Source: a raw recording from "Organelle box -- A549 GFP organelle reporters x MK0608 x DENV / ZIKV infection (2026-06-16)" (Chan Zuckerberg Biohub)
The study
Live human lung adenocarcinoma A549 cells carrying one GFP organelle marker and one mCherry virus reporter are filmed with or without dengue or Zika virus, and with MK-0608 (an inhibitor of viral genome replication) or its solvent DMSO.

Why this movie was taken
It is one of 16 fields of the dengue-infected, DMSO vehicle condition (well C2), within a set comparing infection and drug; it was not chosen for its content. Top left: GFP-TOMM20 (mitochondrial outer membrane), maximum projection that may not span the whole cell depth. Top right: label-free phase, one plane. Bottom left: mCherry pAL40, a dengue infection sensor; from general knowledge, such sensors are anchored in the endoplasmic reticulum and move to the nucleus when the viral protease cuts them. Bottom right: merge, GFP green, mCherry magenta. Spinning-disk confocal, 0.353 µm per pixel. Four frames, at 0, 6, 12 and 18 h after the first; filming began a few hours after virus addition, dose not given. Cells may move, divide or detach unseen between frames. Contrast is fixed, gamma 0.7, and bright parts can saturate; bleaching, drift and focus are uncorrected.

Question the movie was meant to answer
Do the sensor's distribution, the mitochondria and the cells' appearance or number change over 18 h of filming after dengue virus was added without antiviral, and if so, when and in which cells?

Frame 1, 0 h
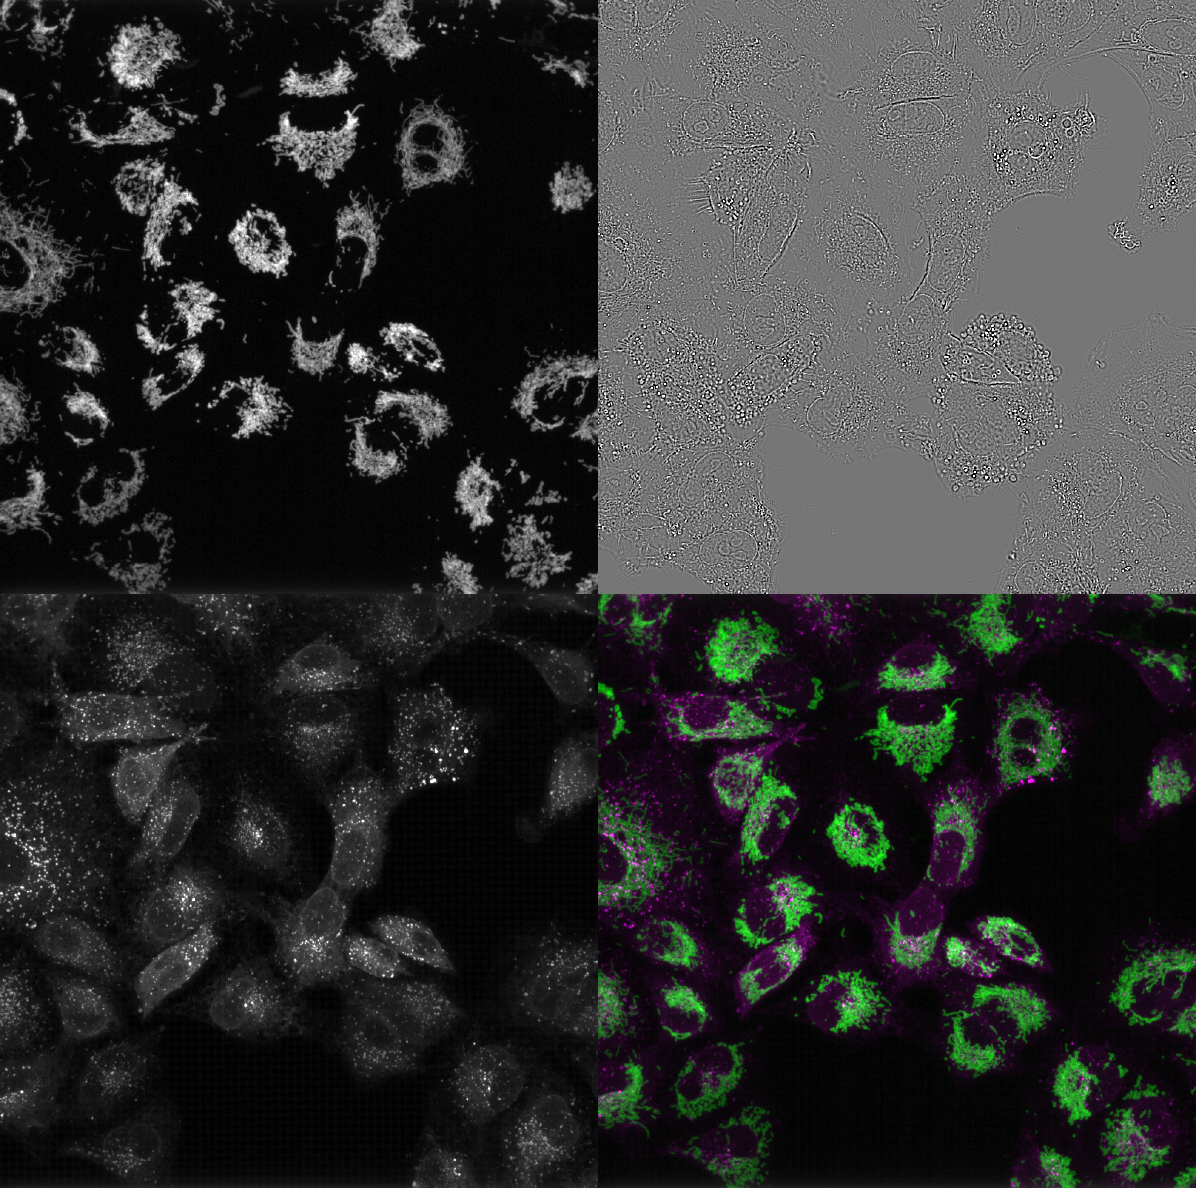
These A549 cells are lung epithelial carcinoma cells a few hours after meeting dengue virus, with no antiviral to slow it. Dengue's RNA genome is translated at the ER into a polyprotein that the viral NS2B-NS3 protease helps cut, and the genome is copied in remodelled ER membrane. The pAL40 sensor exploits that protease: intact, it should stay tethered to the ER; cut, its mCherry should gather in the nucleus, as a similar sensor does in U2OS cells (PMC9640912), reporting viral protein production rather than virus entry. TOMM20 shows whether mitochondria change alongside; dengue is reported to elongate them (PMC8540793), yet in A549 cells its protease cuts mitofusins and impairs fusion (PMC4696832).

At this point no cell shows clear sensor release. mCherry lies through the cell bodies, in bright puncta and as a thin rim round many nuclei, as expected for a protein in the ER and nuclear envelope. Several elongated cells have nuclei about as bright as their cytoplasm, but uninfected cells do too, so this need not mean cutting. The puncta are probably sensor in lysosomes, where mCherry resists degradation. Expression varies widely between cells, so each nucleus must be judged against its own cytoplasm. Mitochondria form threads and short rods packed around or to one side of the nuclei, including around both apparent nuclei of one cell. Most cells are flat and attached in an incomplete sheet. A few clusters are crowded with round vesicles or blebs; uninfected fields contain similar clusters, so they may reflect culture or handling stress rather than virus.

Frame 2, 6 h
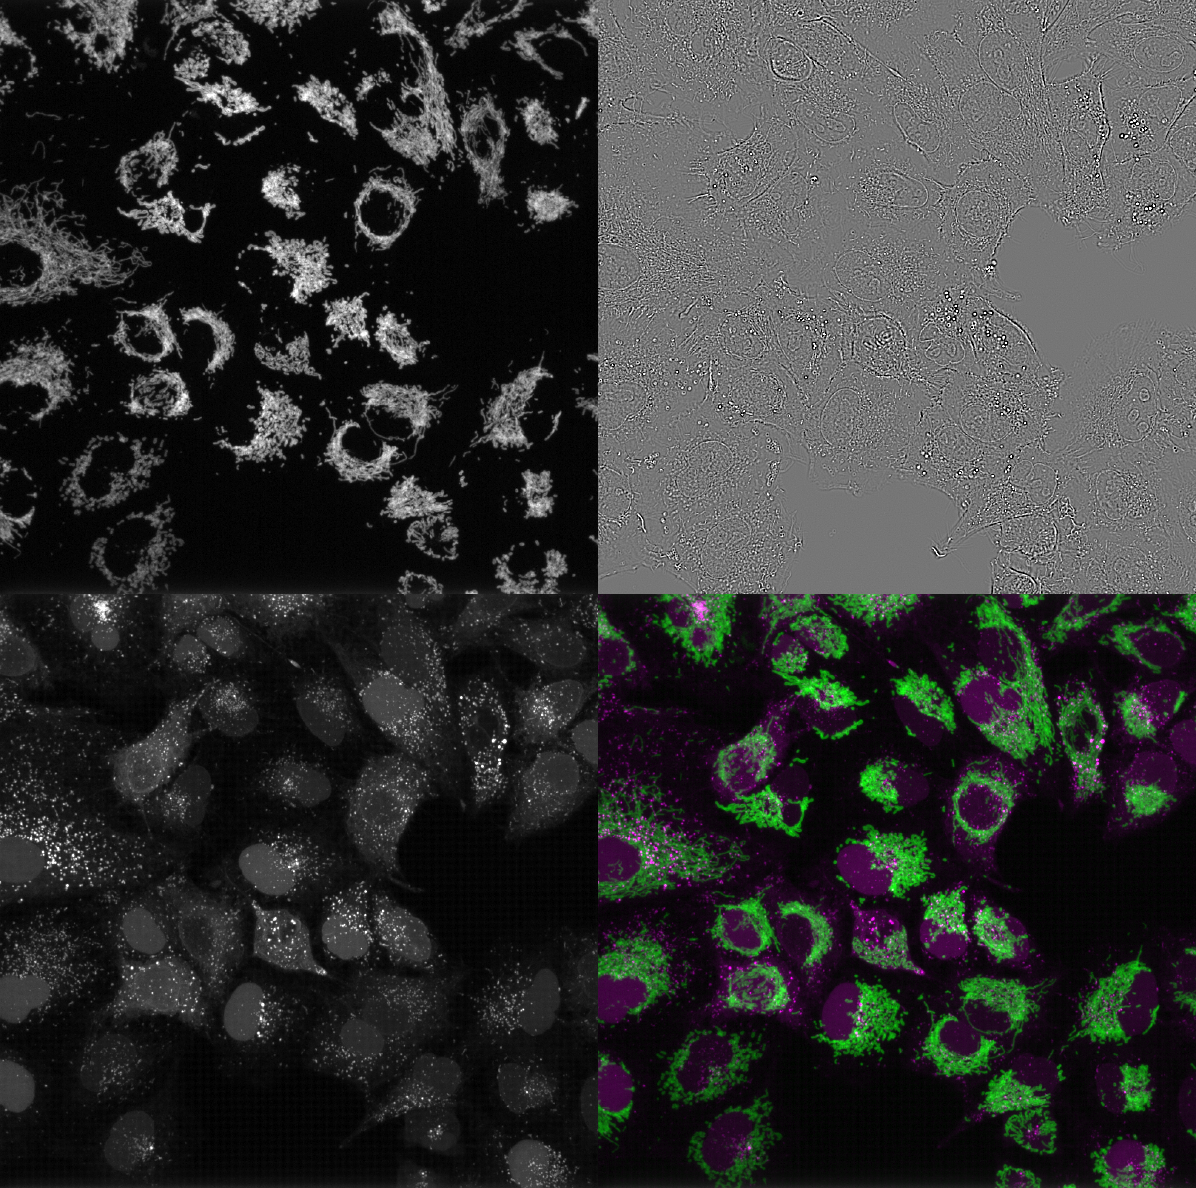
Dengue protease has probably become active in most of these cells, because mCherry has begun to leave its diffuse cytoplasmic distribution and fills nuclei. In the very large cell at the field's edge, the nucleus, dark at 0 h, is now evenly filled, and many other cells show smooth oval nuclei brighter than their surrounding cytoplasm. This is what cutting the sensor from the ER should produce, and it implies that the viral polyprotein is being translated. Uninfected cells at the same time keep dim nuclei with a sensor rim, which argues against virus-independent cleavage.

The response is uneven. Filled nuclei differ several-fold in brightness, and many responders still hold cytoplasmic sensor, so cutting is under way rather than complete. A spindle-shaped cell rich in puncta, an elongated cell beside the open area and several others still lack a filled nucleus, probably through later or absent infection, or low protease. Puncta persist even in responders, as expected if they are lysosomal sensor already beyond the protease's reach.

Mitochondria are still threads or short rods in responders and non-responders alike, the same mixture as at 0 h. Cells have rearranged but stay spread, and the heavily vesiculated clusters are less evident, so that early appearance has not led to obvious widespread death.

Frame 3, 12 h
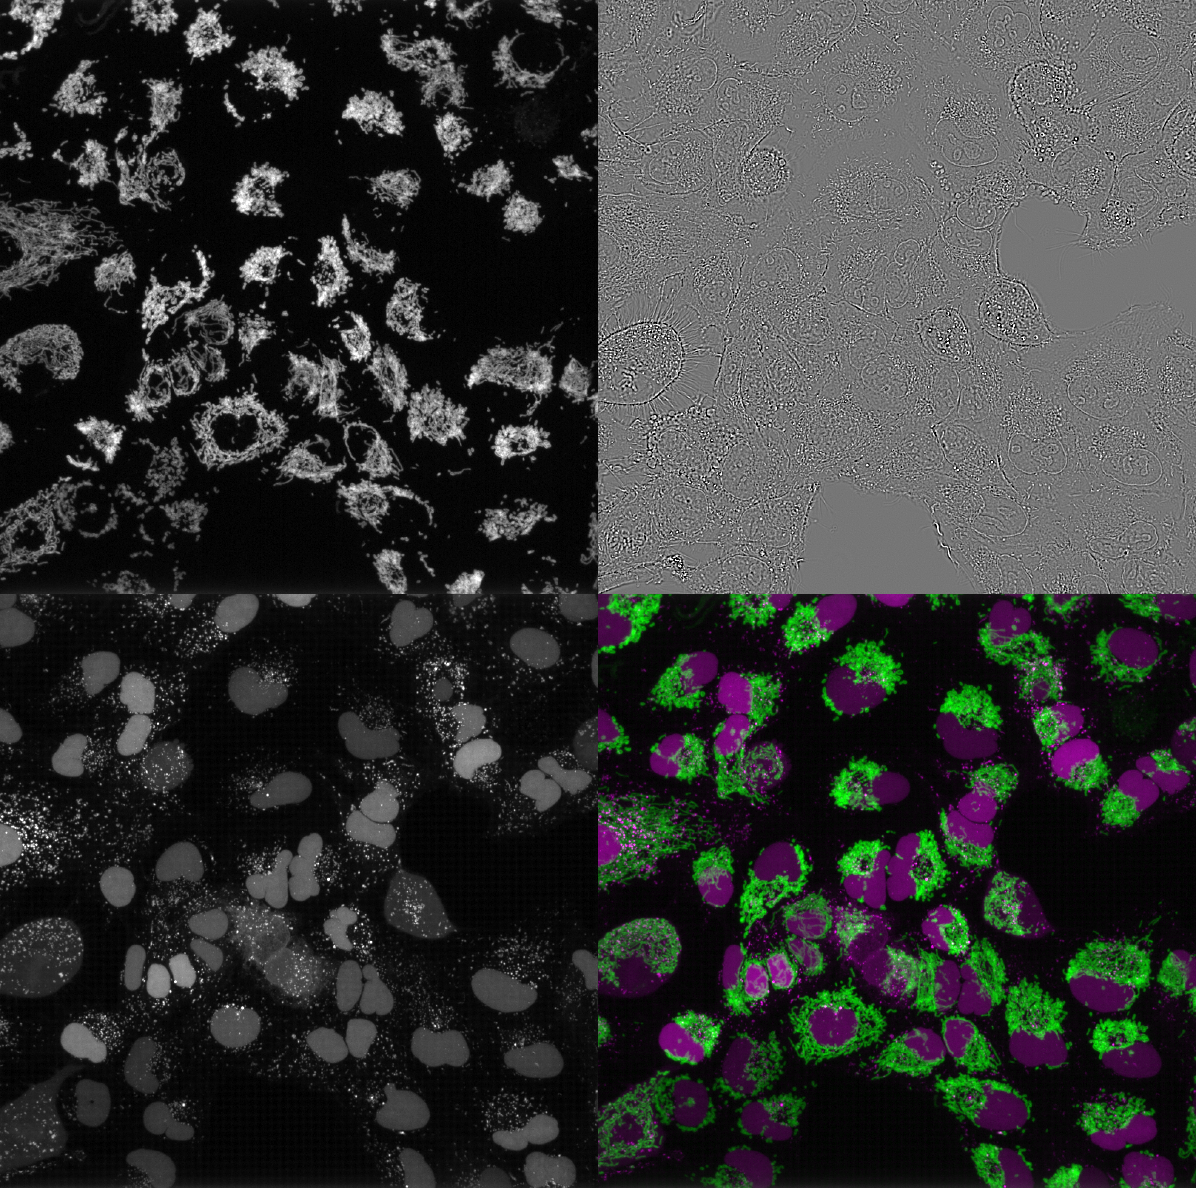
Dengue protease activity has probably spread to most cells and continued in early responders: mCherry now sits mainly in sharply filled nuclei, while the cytoplasm around them has lost most of its diffuse signal. The very large cell's nucleus is about three times brighter than at 6 h, consistent with cut sensor accumulating. The near-synchrony suggests that many cells were infected early, although later spread is possible.

Two touching cells near the centre do lag. Their sensor still fills the cytoplasm about as strongly as the nucleus, and their nuclear outlines are intact, so they are in interphase with sensor mostly uncut.

Other cells with diffuse mCherry are probably dividing. One large rounded cell held by retraction fibres has short, thick rods resembling condensed chromosomes in its mitochondria-free centre, and even mCherry with no nuclear edge; a broad cell at the lower margin looks similar. Once the nuclear envelope opens, cut sensor would mix with the cytoplasm, so these cells need not lack protease. A smaller rounded cell and one beside the open area cannot be classed.

In many responders, mitochondria are packed against one side of an indented or lobed nucleus. Flaviviruses gather ER into perinuclear replication compartments (PMC10754076) that might press on nuclei, but uninfected A549 cells also show lobed nuclei cupped by mitochondria, so the shape need not be viral. Mitochondria show no general fragmentation.

There is no net cell loss; more nuclei are visible, including close pairs, suggesting division or immigration.

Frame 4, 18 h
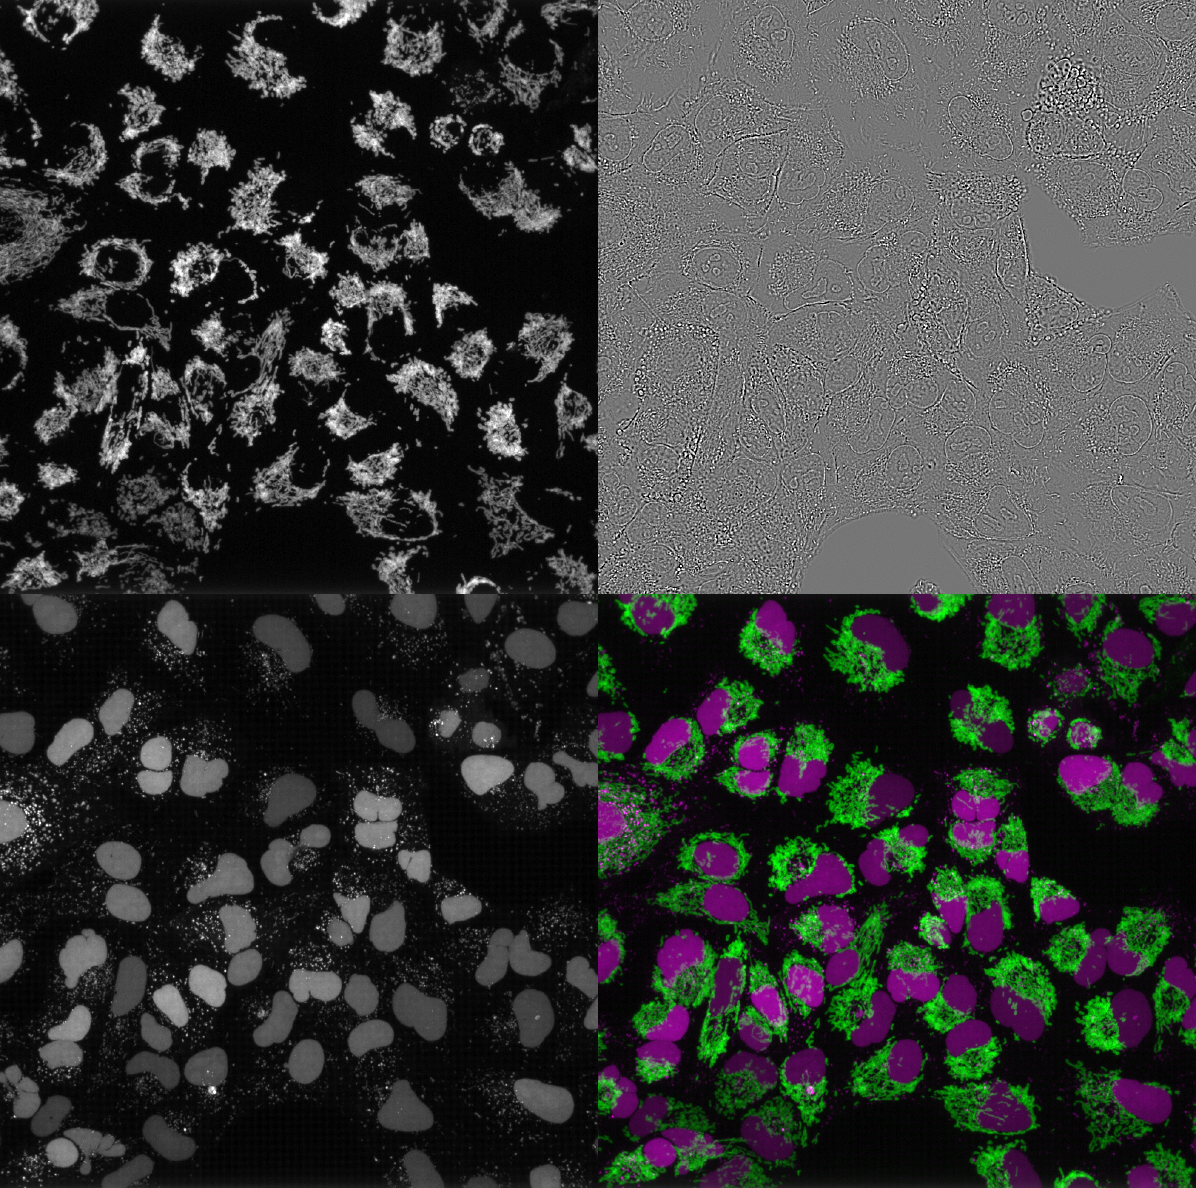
Dengue protease signalling now looks nearly field-wide: almost every cell carries mCherry in a filled nucleus, and nuclei are brighter still than at 12 h. The central area where two interphase cells were diffuse at 12 h now holds only filled nuclei, so those two probably cut their sensor late, although they cannot be followed individually. The large rounded cell with retraction fibres has given way to spread cells with filled nuclei, which fits mitosis and re-spreading, the reformed nuclei having re-imported cut sensor; its fate was not filmed.

Nuclei are often indented, and a few in one crowded area are strongly multilobed. Uninfected A549 cells at the same time also have grape-like, lobed nuclei, so faulty division, crowding or the cell line itself could explain this without virus. Mitochondria remain threads and short rods, commonly cupping one side of the nucleus, with no general collapse and no measurable shift in length from uninfected cells.

Damage is local. In the upper-right cluster, a cell covered in large blebs has a small, dimmer nucleus and only sparse, dim mitochondrial fragments, and is probably dying; a blebbing cell with a small nucleus was already there at 12 h. Beside it, two small cells have mitochondria ringing compact nuclei. Those nuclei match in size, about 79 µm² each, half the usual area, and in brightness, which fits newly divided sisters better than two separate deaths, though shrinkage cannot be excluded. Elsewhere the sheet stays dense and the lower gap has narrowed, so widespread sensor activation precedes any mass cell loss.

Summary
PAL40 reports dengue protein production. The intact sensor should stay on the ER, and the viral protease releases mCherry into the nucleus. At 0 h the A549 cells held mCherry through the cytoplasm, round nuclei and in puncta, with no clear nuclear release. By 6 h most nuclei were filling, including that of the very large cell at the field's edge, although several cells still lacked a filled nucleus. By 12 h most cells had bright nuclei and a cytoplasm cleared of diffuse sensor; two central interphase cells lagged. By 18 h nearly every cell had responded, including in that central area. This probably means that most cells were infected early and differed in how fast protease built up, though later spread could have added some.

TOMM20-labelled mitochondria stayed as threads and short rods, often gathered on one side of the nucleus. By 12 h many nuclei were visibly indented or lobed. The sheet became denser, presumably through division or immigration. At least one rounded cell at 12 h was probably in mitosis, and spread cells replaced it. At 18 h one blebbing cell was probably dying, beside two small matched cells that may be new sisters.

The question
Yes for the sensor. Relocation is absent or ambiguous at 0 h, under way in most cells at 6 h, in nearly all but two interphase cells and some rounded or dividing ones at 12 h, and almost complete at 18 h. Two uninfected DMSO fields and one uninfected MK-0608 field show no such filling over 18 h, and a second field of the same infected well repeats it, so the change goes with infection. In one infected MK-0608 field filling was rare at 6 h and dimmer and incomplete at 18 h: delayed, not abolished, as expected if incoming genomes are still translated while their copying is slowed. Only the very large cell can be followed with confidence through all four frames, so individual onset times are mostly unknown within 6 h windows. Mitochondria show no general fragmentation, collapse or elongation; a coarse measure of thread length stays flat and matches uninfected fields, though subtle changes could escape it. Cell number rises and gaps close, as in uninfected fields, without widespread detachment. Probable death is confined to a small cluster at 18 h. These are few fields from single wells, so effect sizes remain uncertain.

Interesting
1. Many nuclei are indented or lobed at 12 and 18 h, with mitochondria cupping them. Perinuclear replication membranes could press on the nucleus, but uninfected cells show lobed nuclei too, and filled nuclei simply reveal shape better. Confidence is high for the shapes and very low for a viral cause. Measure nuclear shape at matched density with a DNA or lamin label, with and without virus and MK-0608, and stain NS3 or double-stranded RNA.

2. Cells probably keep dividing after cutting the sensor. A rounded cell at 12 h has chromosome-like rods and evenly spread mCherry, and close, equally bright nuclear pairs are common later. Mitosis would mix cut sensor back into the cytoplasm and briefly imitate a non-responder. Confidence is moderate: single frames cannot show a division. Film every 10 minutes with DNA and membrane labels.

3. mCherry puncta outlast the diffuse sensor, but the brightest ones fall by about 40% from 12 to 18 h, against about 8% in an uninfected field, despite no fall in cell number. Bleaching or focus alone would not readily explain that difference. If the puncta are lysosomal, cutting may leave less ER-bound sensor to deliver; dengue protease is also reported to cleave the ER-phagy receptor FAM134B (PMC13392929). Confidence is low to moderate. Label lysosomes, count puncta per cell against uninfected cells, and test a cleavage-resistant sensor.

